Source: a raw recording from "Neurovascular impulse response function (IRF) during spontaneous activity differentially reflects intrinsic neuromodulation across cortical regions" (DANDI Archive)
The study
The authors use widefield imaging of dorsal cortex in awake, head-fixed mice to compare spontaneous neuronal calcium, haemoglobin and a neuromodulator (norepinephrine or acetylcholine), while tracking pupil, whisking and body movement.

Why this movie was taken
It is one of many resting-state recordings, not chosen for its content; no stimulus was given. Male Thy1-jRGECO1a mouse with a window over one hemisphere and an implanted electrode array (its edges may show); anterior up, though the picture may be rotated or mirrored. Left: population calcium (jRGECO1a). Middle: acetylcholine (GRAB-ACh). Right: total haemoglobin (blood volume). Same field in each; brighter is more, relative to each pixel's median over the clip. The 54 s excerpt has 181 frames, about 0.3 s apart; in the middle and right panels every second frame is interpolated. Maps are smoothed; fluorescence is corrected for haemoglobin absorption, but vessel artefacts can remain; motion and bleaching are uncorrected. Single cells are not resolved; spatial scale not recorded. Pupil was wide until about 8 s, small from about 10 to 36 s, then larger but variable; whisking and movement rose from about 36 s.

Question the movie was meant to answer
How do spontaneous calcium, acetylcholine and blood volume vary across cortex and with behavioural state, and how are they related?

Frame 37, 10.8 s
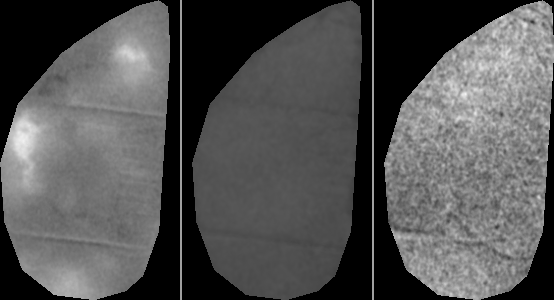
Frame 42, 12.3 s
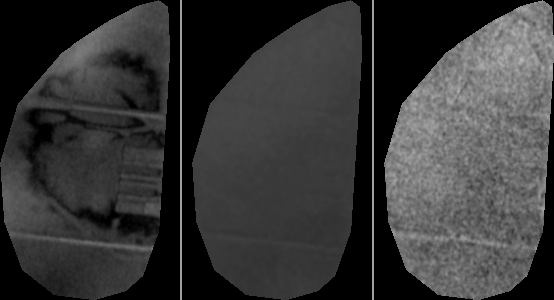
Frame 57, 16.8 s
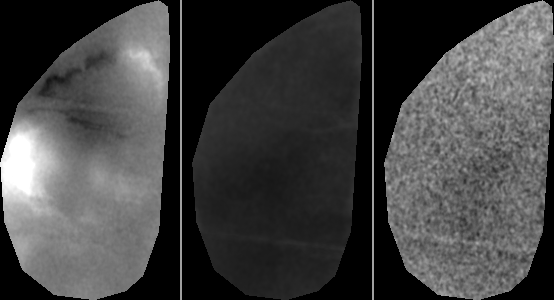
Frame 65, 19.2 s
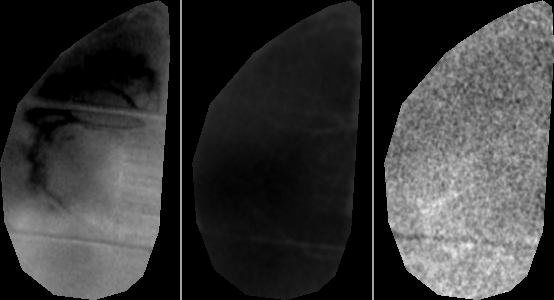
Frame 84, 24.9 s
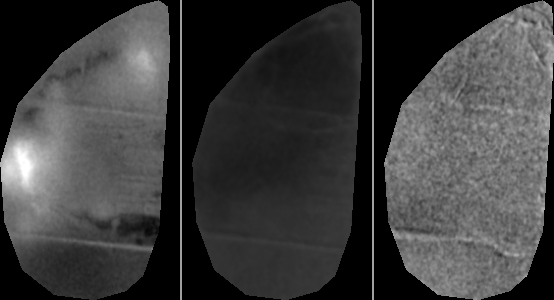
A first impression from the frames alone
Regional acetylcholine pulses at low arousal tend to follow a calcium burst in the same or adjoining cortex by about 0.6 to 2 s. Seen, using timings from the notes: posterior calcium at 5.1 s precedes a posterolateral/central ACh pulse by 6.6 s. Anteromedial and anterolateral calcium at 9.0-9.6 s precedes an anteromedial pulse by 10.2 s. Posterior calcium at 18.0-18.9 s precedes a posterior pulse by 20.4 s, posterolateral calcium at 21.9 s a central/posterolateral pulse by 23.4 s, posterolateral/central calcium at 25.5 s a posterior pulse at 27.0 s, and posterior calcium at 33.6 s a posterior/central pulse at 34.2 s. The notes treated pulses as independent of bursts. Inference: cortical output may recruit topographic basal forebrain neurons, or local activity may promote release from nearby terminals. Two rivals matter. Bursts are frequent, so some burst will precede any pulse by chance. Blood volume also rises about a second after bursts, so over-correction for haemoglobin could create a positive pulse; the notes excluded only uncorrected absorption. Lateral bursts (16.8, 24.9 s) without an obvious matching lateral pulse, and the anterolateral rise at 48.0 s, fit poorly.

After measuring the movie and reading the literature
Acetylcholine steps are real; calcium trigger not shown
In one quiet, small-pupil stretch of one mouse recording, the cortical acetylcholine signal jumped seven times in regional steps, but bursts of nerve-cell activity are so frequent that finding one shortly before each step in the same or neighbouring cortex is about what chance gives; a weaker same-region link is hinted at and remains unsettled.

The first reader proposed that, at low arousal, an acetylcholine pulse tends to follow a calcium burst in the same or adjoining cortex by 0.6-2 s. The tests that would settle this (full 10 Hz runs, uncorrected green light, a mutant sensor, frame-rate facial movement) could not be run, and the tests that could be run mostly went against it.

What is seen: seven acetylcholine steps between 5 and 36 s in one mouse, each complete within one true 0.6 s sample and 4-8% dF/F in size. Six of seven are posterior or central-posterior; the one at 10.2 s is anterior-dominant. They are not all pulses: two plateau for more than two seconds. An eighth, weaker posterior step was left out. Blood volume changes are small, of mixed sign and spatially opposite in five of seven, although at 10.2 s they match. Calcium bleed-through is unlikely: own-area calcium is below median at five of seven steps.

What is not shown: the order. With 'same or adjoining' cortex a burst precedes 7 of 7 steps, but shifted times give 5.6-6.8 of 7 at three thresholds. Calcium in the step's own area is at its null value (p=0.39), and central and medial cortex lean the other way. None of four other acetylcholine movies repeats it (combined z -1.2); planted events were usually visible there. In those four, calcium and acetylcholine are instead positively related near zero lag, consistent with the high correlation in PMC11177117.

What speaks for the reader: restricting the match to the same region, with regions set from acetylcholine alone and thresholds corrected, gives p=0.02, or 0.06 using only the strongest region. Posterior cortex gives p=0.04 for peak and 0.12 for mean calcium, and this depends on which step is left out. Two movies show isolated positive lags near -1 s, and the norepinephrine movie is positive. Power is 0.89 in the posterior test if every step follows a burst but 0.23 if three of seven do. A weak, same-region effect is therefore open.

I conclude that the steps are genuine sensor events in this clip (inferred from shape and the artefact checks), that the claimed rule is not supported as written, and that a narrower same-region version has roughly a one in five chance. Cause and mechanism, including recruitment of basal forebrain cells, are untested. Twitches or micro-arousals, which accompany most spontaneous acetylcholine fluctuations in PMC13251989, remain a live alternative. The source paper was not found; its record does not mention this relation.

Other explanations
1. Local calcium raises the chance of an ACh step about 1 s later in this clip: about 20%; as a general rule across mice and states, about 7%. For: same-region and posterior results. Against: claim as written, own-area calcium, central and medial cortex, 0 of 4 movies. Even if the order holds, cortical recruitment of cholinergic cells is untested.
2. Haemoglobin over-correction: about 3%. Against: HbT change at the step is -0.25 to +0.39 uM with mixed sign (-0.73 to +0.49 by 0.6 s later); tile correlation of ACh step with HbT is negative in 5 of 7; 9-25% per uM would be needed; outside steps the slope is -0.06%/uM, r -0.01. For: at 10.2 s HbT rises with matching map (r 0.66-0.75), weakly at 6.6 s (r 0.20-0.38). Oxy- and deoxyhaemoglobin separately were not testable.
3. jRGECO1a bleed-through: about 2%. Reported at 3-9% of green intensity on what appears to be this platform (PMC11177117). It would be simultaneous, yet own-area calcium is below its clip median at 5 of 7 steps.
4. Light or motion step: about 5%. Against: regional with graded front, no matching step in other panels. Motion was not corrected, and plateaus at 23.4 and 34.2 s are less sensor-like than a decay.
5. Twitches or micro-arousals trigger the steps: about 30%, compatible with independence from local calcium. Untested: behaviour is given only as 2 s means.
6. Shared drive near zero lag: seen in 4 of 4 other ACh movies (lag-0 r 0.20-0.39, z 2.3-4.6); weak here (r 0.08 at 0 s, 0.16 at -0.3 s).

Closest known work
Nearest opened: PMC11177117, apparently the same or a related platform, jRGECO1a + GRAB-ACh3.0 + HbO/HbR. Same: spontaneous calcium and ACh compared, high correlation. Differs: motor-cortex example; in the passages read no regional steps at small pupil and no calcium lead of about 1 s.
PMC10238096 (opened): cholinergic axons carry a shared behavioural-state signal plus a weaker heterogeneous part. Differs: axon calcium, not paired with local cortical bursts in the passages read.
PMC13251989 (opened): most spontaneous cortical ACh fluctuations accompany brief facial twitches. Differs: fibre recordings; supports rival 5.
PMC5603709 (opened): basal forebrain and auditory cortex differ in temporal coordination. Differs: electrophysiology, no ACh sensor.
PMC10661869 (Lohani 2022): tried, not in the open collection; the key unread comparison.
Left as possibly new: only the regional step-like events (7 in one clip) and an unproven same-region calcium lead; papers were read in passages, so absence from print is not established.

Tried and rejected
Gain-boosted viewing saturated calcium and was not used for timing. One extreme of 14 lags in the map correlation (r -0.32 at +1.2 s) was not claimed. Anteromedial and anterolateral calcium at -0.6 to 0 s (p<0.01, two steps each) is effectively simultaneous at this sampling. Higher lateral calcium after lateral steps (p=0.01, 3 steps) is too few. z values from tiles use circular shifts of autocorrelated, spatially shared signals and are approximate. In my first draft I called the same-region result a one-threshold artefact; the calcium-blind, threshold-corrected test was kinder to the reader, so I raised its probability.
Could processing produce the result? Interpolation of alternate ACh frames can shift an apparent onset by one 0.3 s frame but cannot make the steps, which are in true samples. Per-pixel clip-median subtraction only sets an offset. Smoothing is 0.8-1.5 px, far smaller than the steps. Calcium kept every 3rd of 10 Hz frames and may miss brief bursts. The short excerpt limits the number of events. The authors' haemoglobin correction is addressed as rival 2.

